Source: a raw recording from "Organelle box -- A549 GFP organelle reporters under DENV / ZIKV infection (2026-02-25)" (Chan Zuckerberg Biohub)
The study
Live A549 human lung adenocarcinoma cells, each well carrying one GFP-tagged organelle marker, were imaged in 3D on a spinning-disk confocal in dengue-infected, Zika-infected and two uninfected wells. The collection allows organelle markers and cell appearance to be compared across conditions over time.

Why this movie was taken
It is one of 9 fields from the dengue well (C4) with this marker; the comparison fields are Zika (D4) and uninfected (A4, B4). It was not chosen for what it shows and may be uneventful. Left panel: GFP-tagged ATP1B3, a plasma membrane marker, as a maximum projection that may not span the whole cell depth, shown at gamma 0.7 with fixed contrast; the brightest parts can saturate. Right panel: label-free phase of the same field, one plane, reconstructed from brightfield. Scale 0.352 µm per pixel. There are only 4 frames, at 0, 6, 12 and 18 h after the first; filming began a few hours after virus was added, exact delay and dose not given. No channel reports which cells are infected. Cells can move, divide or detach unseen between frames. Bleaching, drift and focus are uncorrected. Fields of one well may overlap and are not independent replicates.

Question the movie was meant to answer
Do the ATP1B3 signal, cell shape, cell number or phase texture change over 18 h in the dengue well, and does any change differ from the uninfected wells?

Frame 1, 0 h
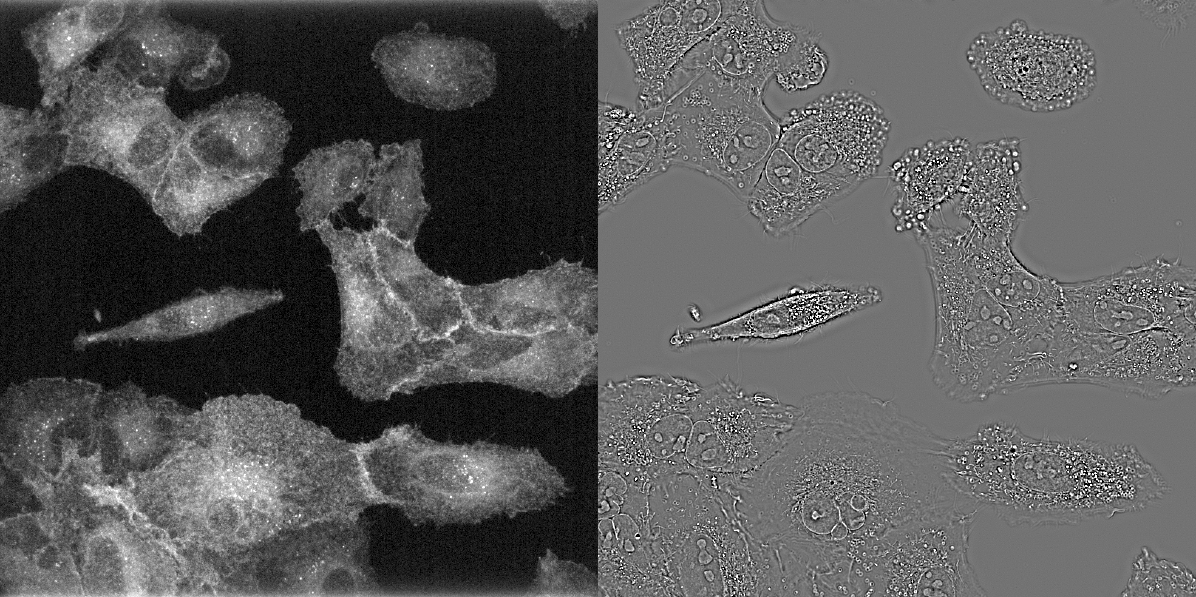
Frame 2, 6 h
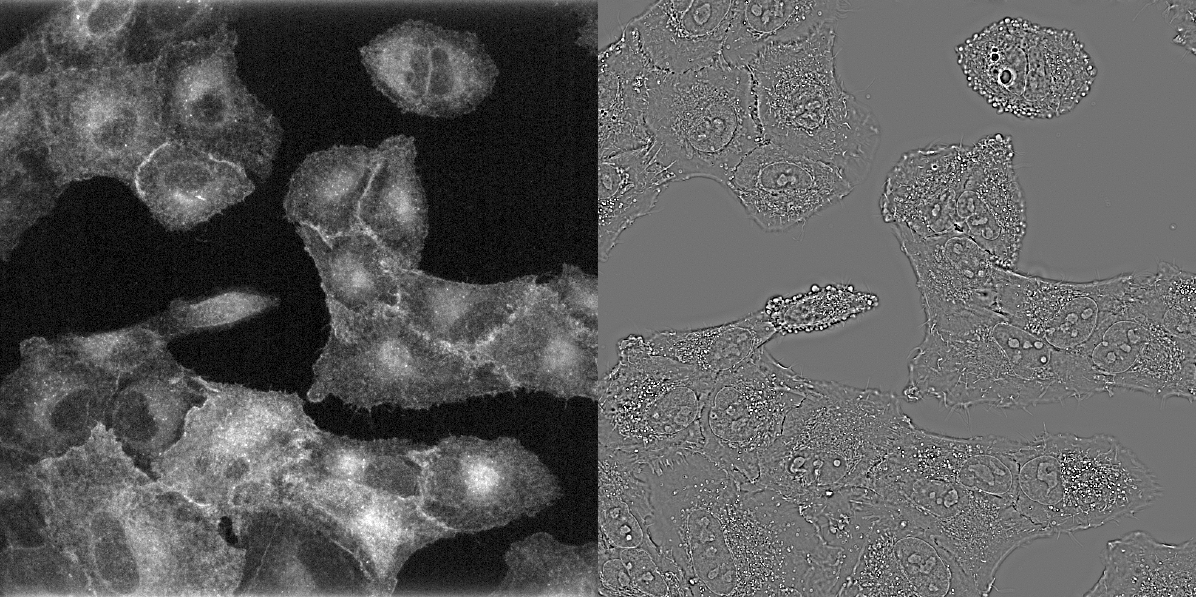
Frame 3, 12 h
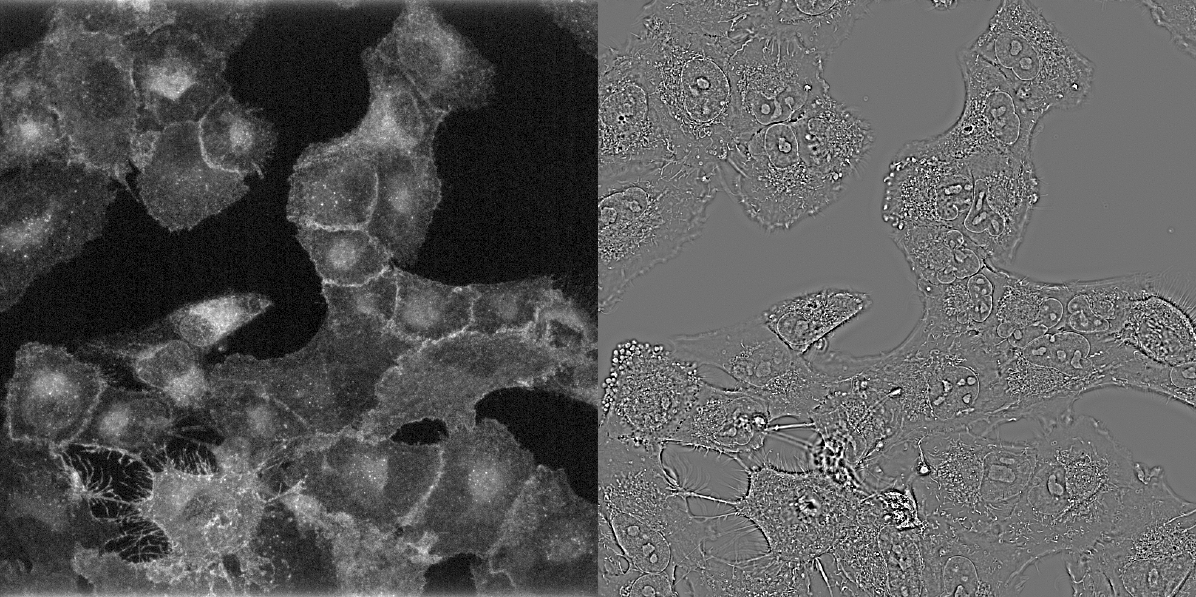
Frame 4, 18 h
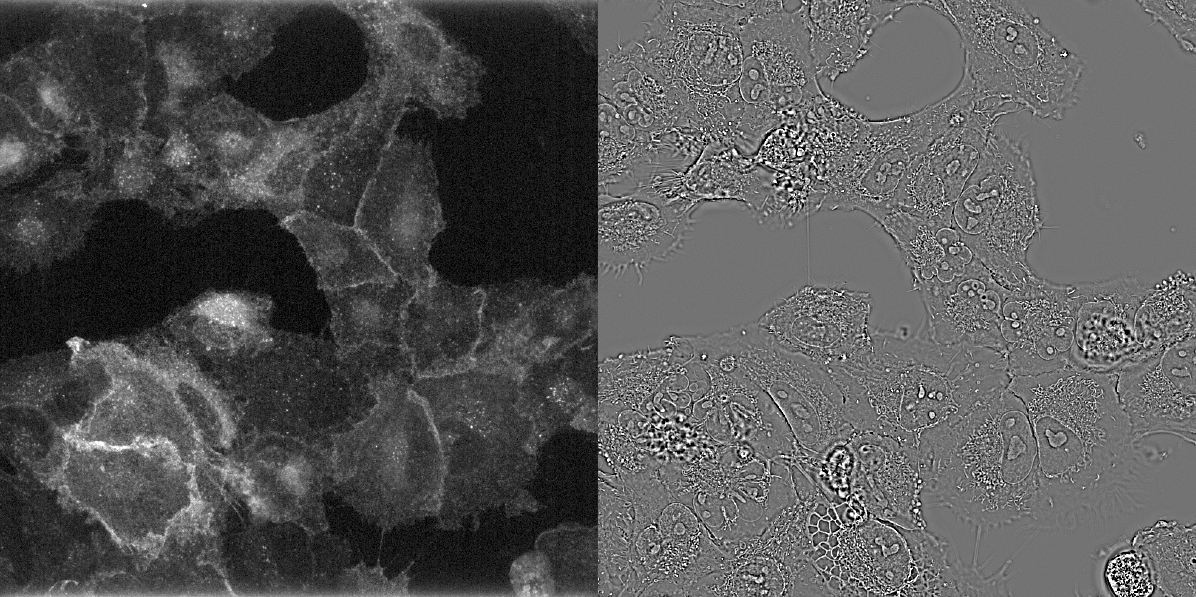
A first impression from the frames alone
ATP1B3 fades by about 44% while cells stay spread and joined. Seen and measured in the notes: mean ATP1B3 per cell-covered area falls by about a quarter from 6 to 12 h and by another fifth from 12 to 18 h, while borders and fine texture stay crisp. Two other dengue fields fall by 43% and 16%; three uninfected fields change by only -8 to +6% although they spread more. This makes bleaching or thinning alone unlikely. Inference: pump subunit is not replaced as it turns over (dengue represses host translation in other work), is degraded faster, or GFP is lost generally. Loss of pump could matter for ion balance and cell volume, but function was not measured.

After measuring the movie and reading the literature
Cells in virus-infected wells lose sodium-pump signal
In 3 of 4 fields from dengue- or Zika-infected wells, lung cells lost 43-47% of a fluorescently tagged sodium-pump subunit's signal per cell-covered area over 18 hours, which 0 of 2 uninfected fields did; the cause was not tested, and an earlier protein survey had already found this subunit halved in one fraction of dengue-infected cells of the same line.

The sodium pump needs a beta subunit to reach and stay at the cell surface. This movie shows one, GFP-tagged ATP1B3, in a dengue-infected well. Nothing here reports which cells are infected, how fast protein is made or lost, or how thick cells are, so cause and mechanism are untested.

What is seen is a real fade. With gamma undone and background subtracted, mean signal per cell-covered area falls 238, 221, 170, 136 over 18 h (-43%); total signal falls 29% while the sheet covers more area. A second mask agrees. Borders stay crisp and most cells stay spread, with a few rounded or disrupted bodies late.

A net fall of 43-47% occurs in 3 of 4 virus-well fields (2 of 3 dengue, 1 of 1 Zika) and 0 of 2 uninfected fields (0 and +7%). The exception, DENV_5, ends 16% lower per area, with overlapping intervals and a higher total, after a late fall. There is one well per virus.

Could imaging do this? Ordinary bleaching is unlikely, since controls hold. But all three dengue fields step down together from 12 to 18 h, and DENV_2 dims nearly proportionally, so a fault in that well at the last frame may contribute. It cannot explain the main field's earlier 23% fall, its brightest pixels holding level at 18 h, or the steady Zika decline. A maximum projection under-reads flat cells; controls spread more without fading, and the thin zone near free edges about halves in the strongly fading fields against 3-20% in controls, though DENV_5 falls only 11% there.

Infection is the likely cause. Some cells in the dengue field have deeply lobed nuclei beside a juxtanuclear mass, resembling flavivirus replication compartments; this was not counted, and notched nuclei occur in controls. Dengue represses host translation, including in A549 cells, so failure to replace the subunit is the simplest mechanism. Whether the surface empties first is unresolved: blob/surround ratios suggest it in 3 of 4 virus fields, but both hand-followed cells show the reverse. ER retention of a pump beta subunit under high CO2 is a precedent only.

The central result is in print. A 2014 proteomic study of DENV-2-infected A549 cells lists ATP1B3 at 0.50 of mock at 28 h, in a nuclear fraction. The movies add timing, cell-to-cell variation and one similar Zika field. The record has no paper.

Decisive: z-stack sums per cell, replicate wells, other GFP markers, an infection stain with endogenous ATP1B3 and ATP1A1, and a translation inhibitor in uninfected cells.

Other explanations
1) Illumination, focus or bleaching: about 0.1. Controls on the same schedule do not fall, so ordinary bleaching is unlikely. A fault limited to well C4 at 18 h is not excluded: all 3 dengue fields drop together then, and DENV_2 dims nearly proportionally. Against it as the whole cause: the main field already fell 23% from 6 to 12 h, when DENV_2 fell 8% and DENV_5 rose 3%; the brightest 1% of the main field did not drop at 18 h (f4/f3 1.01); Zika, another well, falls from the start.
2) Thinning or the projection: about 0.15 as main cause. A maximum projection that may not span the cells reads less from flat cells or if membrane leaves the stack. Controls spread more (0.51 to 0.82; 0.50 to 0.71) without a fall; the band near free edges fell 186 to 97 (main), 146 to 78 (DENV_2), 192 to 74 (ZIKV_6), against 194 to 155 and 145 to 141 in controls; but DENV_5 fell only 125 to 111, inside the control range. Thickness was not measured.
3) Surface depletion with juxtanuclear retention: about 0.15 as an important contributor. FOR: blob/surround ratio 2.22 to 2.79 (main), 2.37 to 3.13 (DENV_2), 2.45 to 3.58 (ZIKV_6); controls 2.38 to 2.54 and 2.37 to 2.58. AGAINST: DENV_5 2.59 to 2.73, like controls; blobs also fade (main 354 to 223); both followed cells go the other way; the blob list includes border and non-juxtanuclear points.
4) General reporter loss, or bright cells moving or dividing in a mixed-brightness population: about 0.15; no other marker was available. Rivals overlap.

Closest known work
Nearest: PMC3966871 (opened): SILAC proteomics of A549 cells, DENV-2, m.o.i. 5, 28 h; Table 2 lists ATP1B3 at 0.50 of mock (4 peptides). Same protein, cell line, virus and similar size. Differs: endogenous protein, nuclear fraction, one time point, no imaging or Zika; ATP1B3 did not appear in the passages of the cytoplasmic table I read. PMC5225315 (opened): host translation repression by DENV and ZIKV, DENV also in A549; the proposed mechanism, no pump measurement in the passages read. PMC10754076 (opened): flavivirus ER clusters converge into perinuclear replication compartments; resembles the juxtanuclear masses, no pump in the passages read. PMC7073107 (opened): high CO2 retains the pump beta subunit in the ER and lowers surface pump in alveolar cells; precedent for retention, no virus. PMC7363852 (opened; only a reference passage returned): by its abstract pump inhibitors block Zika. PMC13705241 (opened): West Nile virus lowers junction and matrix proteins in Huh7; no pump passage found. Left as new: live timing, cell-to-cell variation, and a similar fall in one Zika field.

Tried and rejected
One global dimming factor: rejected for the main field, not for DENV_2. Cell loss as cause: rejected for the main field (covered area rises while total falls). Preferential surface loss as headline: not adopted; blob ratio and followed cells disagree, and the deep/edge ratio has no consistent trend (main 1.52 to 1.45, DENV_2 1.65 to 1.52, DENV_5 1.90 to 1.46, ZIKV_6 1.56 to 2.04; controls 1.48 to 1.67, 1.00 to 1.14). Not done: per-cell segmentation, nucleus count, blind scoring of nuclear lobing, the remaining listed movies (limit of 5).

